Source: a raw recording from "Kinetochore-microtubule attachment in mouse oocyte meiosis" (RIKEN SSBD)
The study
The authors ask how the stability of kinetochore-microtubule attachments is regulated in space and time during meiosis I in mouse oocytes, including the part played by Aurora B and C kinases.

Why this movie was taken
It is one recording from a set using a FRET sensor of Aurora B/C activity fused to histone H2B, which places it on chromatin. The archive says 500 nM AZD1152, an Aurora kinase inhibitor, was added 1.5 h after nuclear envelope breakdown. The frame of addition is not recorded, and the set may include untreated controls, so treatment of this oocyte is unsure. Left: confocal fluorescence, maximum projection of 5 planes 5 µm apart; green is the donor channel (shorter wavelength), magenta the acceptor channel (longer wavelength). They are scaled separately, so hue is not a calibrated FRET ratio. Right: transmitted light, middle plane only. There are 47 frames, about 5.03 min apart, from 0 to 231.3 min; the stage at time 0 is unknown. Field 30 µm, 0.119 µm per pixel. Images are smoothed, with fixed contrast and gamma 0.8; bleaching is uncorrected, and whole-field jumps are probably microscope re-centring.

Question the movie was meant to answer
Does the Aurora B/C sensor signal on the chromosomes change over time in meiosis, and does AZD1152 affect it?

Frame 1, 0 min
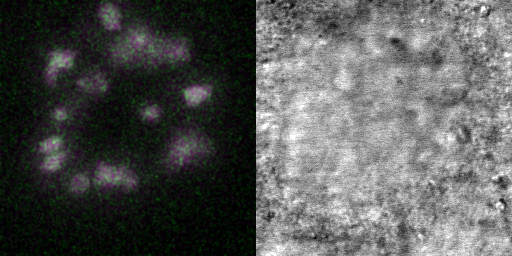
The mouse oocyte is in early meiosis I, probably soon after its nuclear envelope broke down. Its condensed chromosomes, marked by the H2B-anchored sensor, lie as separate clumps in a loose shell roughly 20 µm across around a nearly chromatin-free centre. In transmitted light that region is smooth and ringed by granular cytoplasm, with no clear envelope or nucleolus, which suggests a recently opened germinal vesicle that organelles have not yet filled. A nucleus just before breakdown is not fully excluded.

A mouse oocyte carries 20 bivalents, paired homologues joined by chiasmata. I see about a dozen clumps, so some probably hold several bivalents, and others may lie outside the five planes. In other work, microtubules assemble into a spindle without centrioles, gather bivalents into a belt, then biorient them over hours. Aurora B/C phosphorylates kinetochore proteins, loosening faulty attachments; stable attachment requires that phosphorylation to fall at kinetochores.

The sensor reports the balance of kinase and phosphatase on chromatin; in related designs, phosphorylation lowers FRET, raising donor relative to acceptor. AZD1152 should shift that balance if this oocyte received it. Both channels label every clump now, giving a starting point but no measure of activity.

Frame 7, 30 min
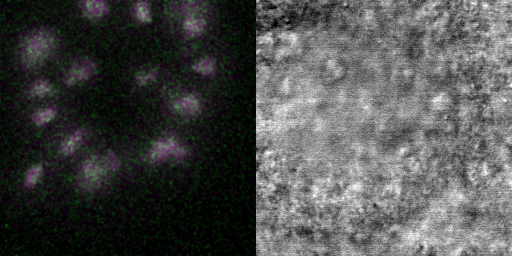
The chromosomes are loosening into more separate bodies but have not begun to gather into a belt. The large upper clump resolves into several smaller ones within about 15 min, and two neighbours on the lower edge of the shell, if I have followed them correctly, part from about 3 to 6 µm between 20 and 30 min. The shell stays at least 20 µm across, with few chromosomes in its middle; some now touch the edge of the field, so its full extent is uncertain.

Because neighbours move relative to each other, this is more than drift. In other mouse oocytes, microtubules growing after envelope breakdown push bivalents outward before the spindle forms. That may be starting here, but microtubules are unlabelled, and rotation or clumps at different depths could also separate them in projection.

Both sensor channels still mark every clump. The slight shift toward acceptor is too noisy to read as a fall in Aurora B/C activity, or as an inhibitor effect.

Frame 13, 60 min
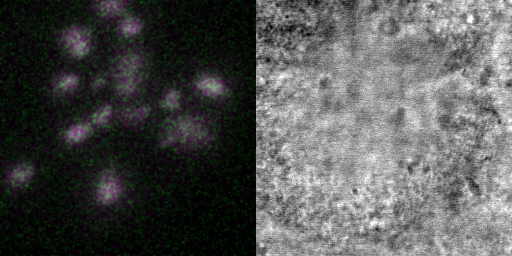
The bivalents now leave the hollow shell and redistribute across its centre, the first large rearrangement in this movie. The shell stays open until about 40 min. Most of the change falls between 40 and 55 min, when chromosomes from opposite sides converge: two that I follow tentatively close from about 20 µm to 5–6 µm apart. The gathering is incomplete, as outliers remain below and on both flanks. The outward spreading suggested at 30 min has therefore given way to inward movement for part of the set.

In other mouse oocytes, motors and microtubules slide bivalents over a growing microtubule ball into an equatorial belt before stable biorientation. This is probably that early congression, but no belt is clear yet. Rotation of the shell could also carry near and far chromosomes in opposite directions in projection. The region stays smooth, so large organelles are still largely excluded.

Both sensor channels persist on chromatin without a consistent shift, so this reorganisation shows no readable change in Aurora B/C activity.

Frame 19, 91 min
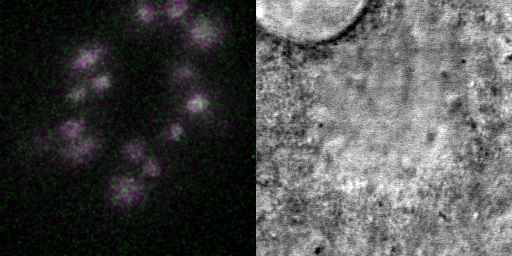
The bivalents now form an open ring around a clear centre, so the gathering at 60 min did not last. The centre empties mainly between 65 and 80 min. One chromatin body there, tracked tentatively, slides to the far flank, moving from about 7 to 12 µm from a bivalent on the near side. The ring persists to 91 min, about 13–16 µm across and at least 20 µm long; its top reaches the field edge.

In other mouse oocytes, bivalents slide over the microtubule ball into a hollow prometaphase belt, where kinetochores meet dense microtubules before biorienting. This could be that belt viewed roughly along the spindle axis. My reading of the 60 min rearrangement as early congression is therefore weakened: those bivalents may have been crossing the ball, or the assembly was turning. A shell with its near and far sides outside the imaged planes remains possible.

Smooth cytoplasm still fills the ring, so organelles remain excluded. From 80 min a sharply bounded, featureless sphere lies beside the ring. Other oocytes of this set hold one too, so it is probably an oil drop left by injecting the sensor's mRNA, or else a vacuole. Both sensor channels persist; acceptor relative to donor has crept up by nearly 10% since the start, gradually and without a step, too little to read as inhibition.

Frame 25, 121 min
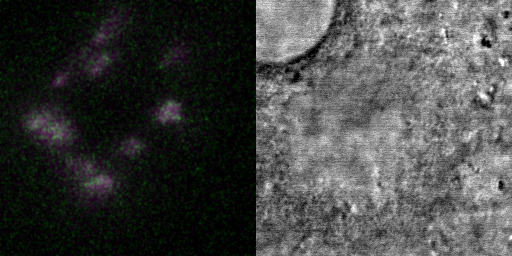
The bivalents hold their open ring for most of this half hour, which makes a brief crossing or turning of the set less likely and favours a lasting prometaphase belt seen roughly end-on. Tracked tentatively, chromosome bodies on opposite flanks stay about 14 µm apart from 91 to 121 min, and smooth, organelle-poor cytoplasm still fills the centre. Small shifts go on within the ring: two clumps on the near flank merge into one elongated body by about 101 min, probably bivalents sliding together or overlapping in depth. No metaphase plate has formed.

Several far-side chromosomes fade or vanish between 116 and 121 min, but a focus change then, seen in the edge of the neighbouring round inclusion, makes departure from the imaged planes more likely than real loss.

If time 0 was envelope breakdown, AZD1152 would have arrived at about 90 min, as this interval opens. Inhibiting Aurora B/C should reduce sensor phosphorylation, probably raising acceptor relative to donor. That balance does sit about 8–10% above its starting value, but it climbed there gradually and shows no step here, so it marks no moment of addition; bleaching of the donor could do the same. The dimming at 121 min affects both channels.

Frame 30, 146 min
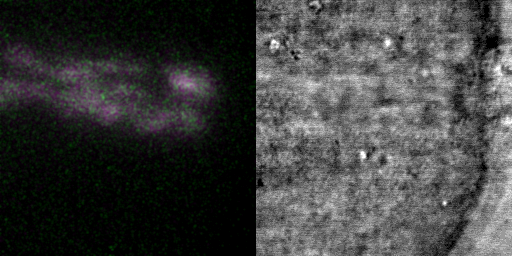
The bivalents give up their open ring and are drawn into a long double band that points at the oocyte surface, which probably marks the start of an early, faulty anaphase I. The far-side chromosomes are back by 126 min, so the earlier dimming was a focus effect. The set then narrows from about 14 µm wide at 136 min to 9 µm now while staying at least 25 µm long and leaving the field. Separate bivalents become continuous streaks along the band from 141 min, as expected if spindle forces drag them lengthwise, although fast movement also blurs them. The rows descend from the ring's two flanks, and no two sets part cleanly. A prometaphase belt merely turning side-on would flatten in a similar way.

The oocyte's edge enters the field from 131 min, partly by re-centring, and by 146 min its cortex is puckered where the band's near end meets it. In another oocyte of this set, a similar streaked band runs through the neck of a forming polar-body lobe. Untreated mouse oocytes usually begin anaphase 7–9 h after envelope breakdown [PMC6168559], while strong Aurora inhibition can bypass the checkpoint that delays it [PMC3937256]. Early anaphase would therefore fit AZD1152 treatment, without proving it.

Acceptor relative to donor starts to slip back from its peak.

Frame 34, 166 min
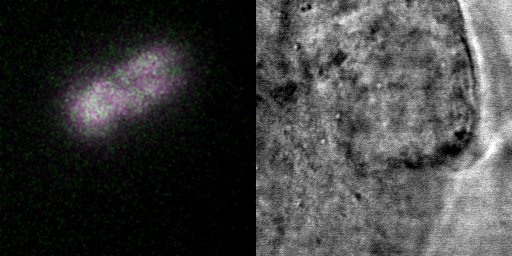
The oocyte now appears to attempt a polar body and fail to part its chromosomes: the stretched chromatin shortens while a furrow and lobe form around it. The band measures about 26 µm at 151 min, 22 µm at 156 min and 15 µm now, and its double rows merge into two touching masses. In failed anaphase, linked or lagging chromosomes would recoil like this. Tilt contributes: at 161 min the edge-side half nearly fades and then returns.

The cortex infolds sharply where the band's tip meets it by 156 min, between two bulges. At 166 min a rounded lobe about 15 µm wide, bordered by a dark line that resembles a furrow, holds the whole chromatin bar. Two other oocytes of this set raise similar lobes around stretched chromatin, so a stress bleb or a section near the cap is less likely here, though neither is excluded. In other work, mouse oocytes in AZD1152 or another Aurora inhibitor begin to extrude polar bodies but cannot finish cytokinesis [PMC3937256].

Both sensor channels brighten as chromatin packs together. Acceptor relative to donor drops back to about its starting value, opposite to the shift expected from fresh inhibition; dense packing, bleaching or focus may cause this.

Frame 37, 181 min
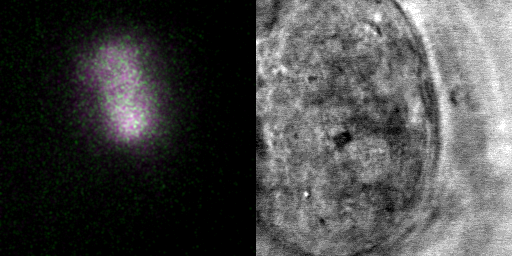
The chromatin stays one bar inside the lobe and swings round as the lobe rounds up, so the attempted division has not parted the homologues. The bar turns roughly 70° in 15 min, mostly after 176 min, and shortens only slightly, to about 13 µm, so the recoil before 166 min has largely ended. Individual bivalents can no longer be told apart; this may be telophase-like packing rather than a metaphase plate, but blur contributes.

The cortex keeps its deep, dark-lined cleft at 171 min, with the chromatin lying within the bulge beside it. By 181 min a smooth oval more than 20 µm wide encloses the chromatin in projection. A polar body that took in all visible chromatin and is not pinching off would look like this; a section near the oocyte's cap could mimic it. Loss of spindle anchorage, or turning of the lobe itself, probably carries the bar round. No partner chromosome set is visible, though one could lie outside the field.

Both sensor channels remain on chromatin, with acceptor relative to donor steady near its starting value.

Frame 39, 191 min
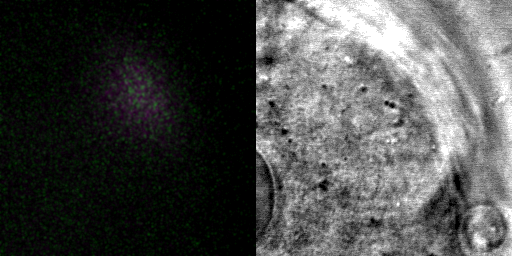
The chromatin stays together as one bar until 186 min, still about 13 µm long and turning only slightly further, so the swing seen before 181 min has slowed. At 186 min the lobe that holds it is bounded on both flanks and about 21 µm wide: all visible chromatin lies inside one large protrusion, and none is seen outside it. That fits an oversized, unfinished polar body better than a metaphase oocyte, though only part of the cell is in view.

By 191 min both sensor channels on chromatin collapse to a faint haze in almost the same place. The transmitted-light section now cuts through different cytoplasm, with sharply resolved granules and the edge of a large round inclusion, so the chromatin has most likely left focus. Dispersal or degradation need not be invoked.

The broader outline at 191 min, with most of its edges outside the field, belongs to this other section and cannot show whether the lobe is being taken back. The rounded body about 5 µm wide outside the cell is probably a cytoplasmic fragment; it shows no chromatin signal and is small for a polar body.

The remaining signal leans toward acceptor but is too weak to indicate Aurora B/C inhibition.

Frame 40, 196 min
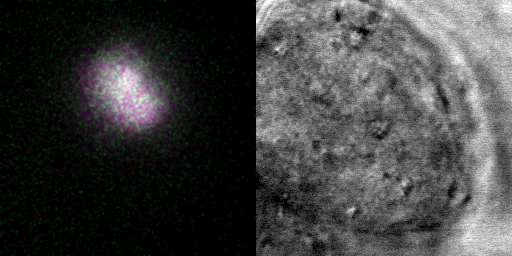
The chromosomes are still together as one compact mass: within 5 min the sensor-labelled chromatin returns about 1–2 µm from where the haze lay at 191 min. This supports the view that the chromatin had left focus, and argues against dispersal or degradation. It is now an oval about 11–12 µm long and 8–9 µm wide, shorter than the bar at 186 min, with no gap or second set. Because a furrow and lobe formed around it earlier, the mass is more likely the unparted product of a failed anaphase than a metaphase plate seen obliquely; blur hides the arms that would settle this.

The section through the cytoplasm has changed again: the large inclusion is gone, and a rounded outline with a dark crease below reappears. The crease probably marks what is left of the furrow. Movement in depth also alters the outline, so I cannot tell how far the lobe has opened back into the oocyte.

Both sensor channels recover together, and acceptor relative to donor returns to its value before the loss of focus, so the lean at 191 min reflected weak signal. Neither channel shows a new AZD1152 effect.

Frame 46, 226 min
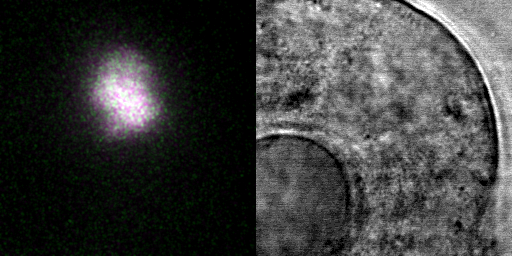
The chromosomes stay gathered as one compact mass while the lobe around them merges into a smooth, rounded oocyte outline, so the attempted polar body has probably been taken back. The crease at 196 min is no longer seen from 201 min, and the edge becomes a single sharp curve by 226 min with no separate body beside it in the field. The chromatin changes little, about 10–11 µm by 8–9 µm, with slight turns. Other oocytes of this set also end with one chromatin mass beside a smoothed cortex, and mouse oocytes under AZD1152 or another Aurora inhibitor are reported to retract their polar bodies [PMC3937256]. Retained homologues would leave the oocyte polyploid. Because the section also moves through depth, a lobe lying outside it remains possible.

A smooth, round compartment about 15 µm across emerges from about 206 min and gains a sharp boundary by 226 min, as a structure coming into focus would. It carries no H2B-anchored sensor, so it is not a re-formed nucleus; it is probably the inclusion seen beside the ring earlier, an oil drop from injection or a vacuole.

Both sensor channels persist and brighten slightly, with acceptor relative to donor unchanged.

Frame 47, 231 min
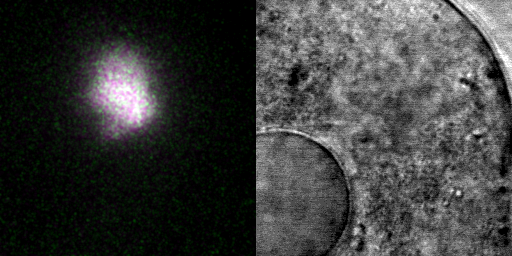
The chromosomes end the recording as one chromatin mass, still roughly 10–11 µm by 8–9 µm and within about 1 µm of its position at 226 min, so homologues have not visibly separated. Its history of stretching, furrowing and recoil favours a failed first division over a metaphase arrangement. Blur still prevents any judgement of individual bivalents or kinetochore attachment.

The oocyte's edge shifts outward by about 2 µm and different granules come into view near the cortex, while the chromosomes and the large round compartment barely move. A slightly different section through depth explains this better than cell growth or spindle migration. The compartment keeps its size, sharp boundary and smooth contents without chromatin signal, as an oil drop or vacuole would. No polar body is visible in the field.

Both sensor channels persist on chromatin with no step between them. Across the movie, the bivalents pass from a scattered shell through a ring and a stretched band to one unparted mass. Acceptor relative to donor rose and fell again by about a tenth, too small and gradual to report Aurora B/C activity without calibration. The failed division is better evidence that Aurora B/C was inhibited than the sensor is, though treatment remains unconfirmed.

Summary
In a mouse oocyte in meiosis I, microtubules assemble a spindle without centrioles and gather 20 bivalents, whose kinetochores must attach stably. In other work, Aurora B/C phosphorylation destabilises faulty attachments, supports the checkpoint that delays anaphase, and is needed for cytokinesis [PMC3937256]. Here the H2B-anchored sensor shows the chromosomes, but microtubules and kinetochores are unlabelled.

At 0 min condensed chromosomes lie in a loose shell about 20 µm across, in early prometaphase. They separate into more bodies by 30 min, and some cross the centre at 40–60 min. By 80 min the centre clears, leaving an open ring until about 126 min, probably a prometaphase belt. From 141 min the chromosomes become a streaked band at least 25 µm long that points at the cortex. The cortex puckers and infolds there (146–156 min), a lobe encloses the chromatin (166–186 min), and the band recoils to 15 µm and then to one mass of about 11 by 9 µm (231 min), beside a smooth cortex without a visible polar body. This is most likely an early anaphase I that failed to part the homologues, with a polar body begun and taken back. Turning and focus changes contribute to the shapes; the haze at 191 min is focus loss.

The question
This movie alone does not answer it. Acceptor relative to donor on chromatin rises gradually by about a tenth up to 126 min and returns to its starting value by 166–171 min as chromatin packs together. There is no step near 90 min or elsewhere, and bleaching, packing and display limits could produce changes this small. Another oocyte of the set (L16) shows that a large change is detectable: its acceptor-to-donor balance nearly doubles in the first 45 min, with donor falling while acceptor rises, as expected when Aurora B/C is inhibited. Two others stay nearly flat, like this one. Inhibition could have preceded the first frame here, or the sensor may differ between oocytes; the archive does not say. All four oocytes end as one chromatin mass, and at least three, including this one, show cortical lobes or furrows around it. Untreated oocytes usually enter anaphase 7–9 h after envelope breakdown [PMC6168559], whereas AZD1152 and another Aurora inhibitor cause polar-body retraction [PMC3937256]. Treatment is therefore probable, with no untreated control identified among the four. An answer needs raw calibrated ratios, the addition time, untreated oocytes and a non-phosphorylatable sensor.

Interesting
1. The oocyte appears to begin and abandon its first division (141–231 min): chromatin stretches toward the cortex, a lobe forms, and everything ends in one mass. I am fairly confident, because other oocytes of the set show it more clearly. Whole-cell imaging of tubulin, membrane and chromosomes, with and without AZD1152, would test it.

2. The bivalents hold an open ring from about 80 to 126 min. This could be a lasting prometaphase belt around a microtubule mass; I am moderately confident, since a partly imaged shell remains possible. Full-depth stacks with tubulin and kinetochore markers would test it.

3. The oocyte contains a smooth, round compartment about 15 µm across (80–131, 191 and 206–231 min) without sensor-labelled chromatin. Similar spheres appear in two other oocytes of the set, so it is probably an oil drop from injection, or else a vacuole; continuity is uncertain. A lipid dye and uninjected oocytes would decide.

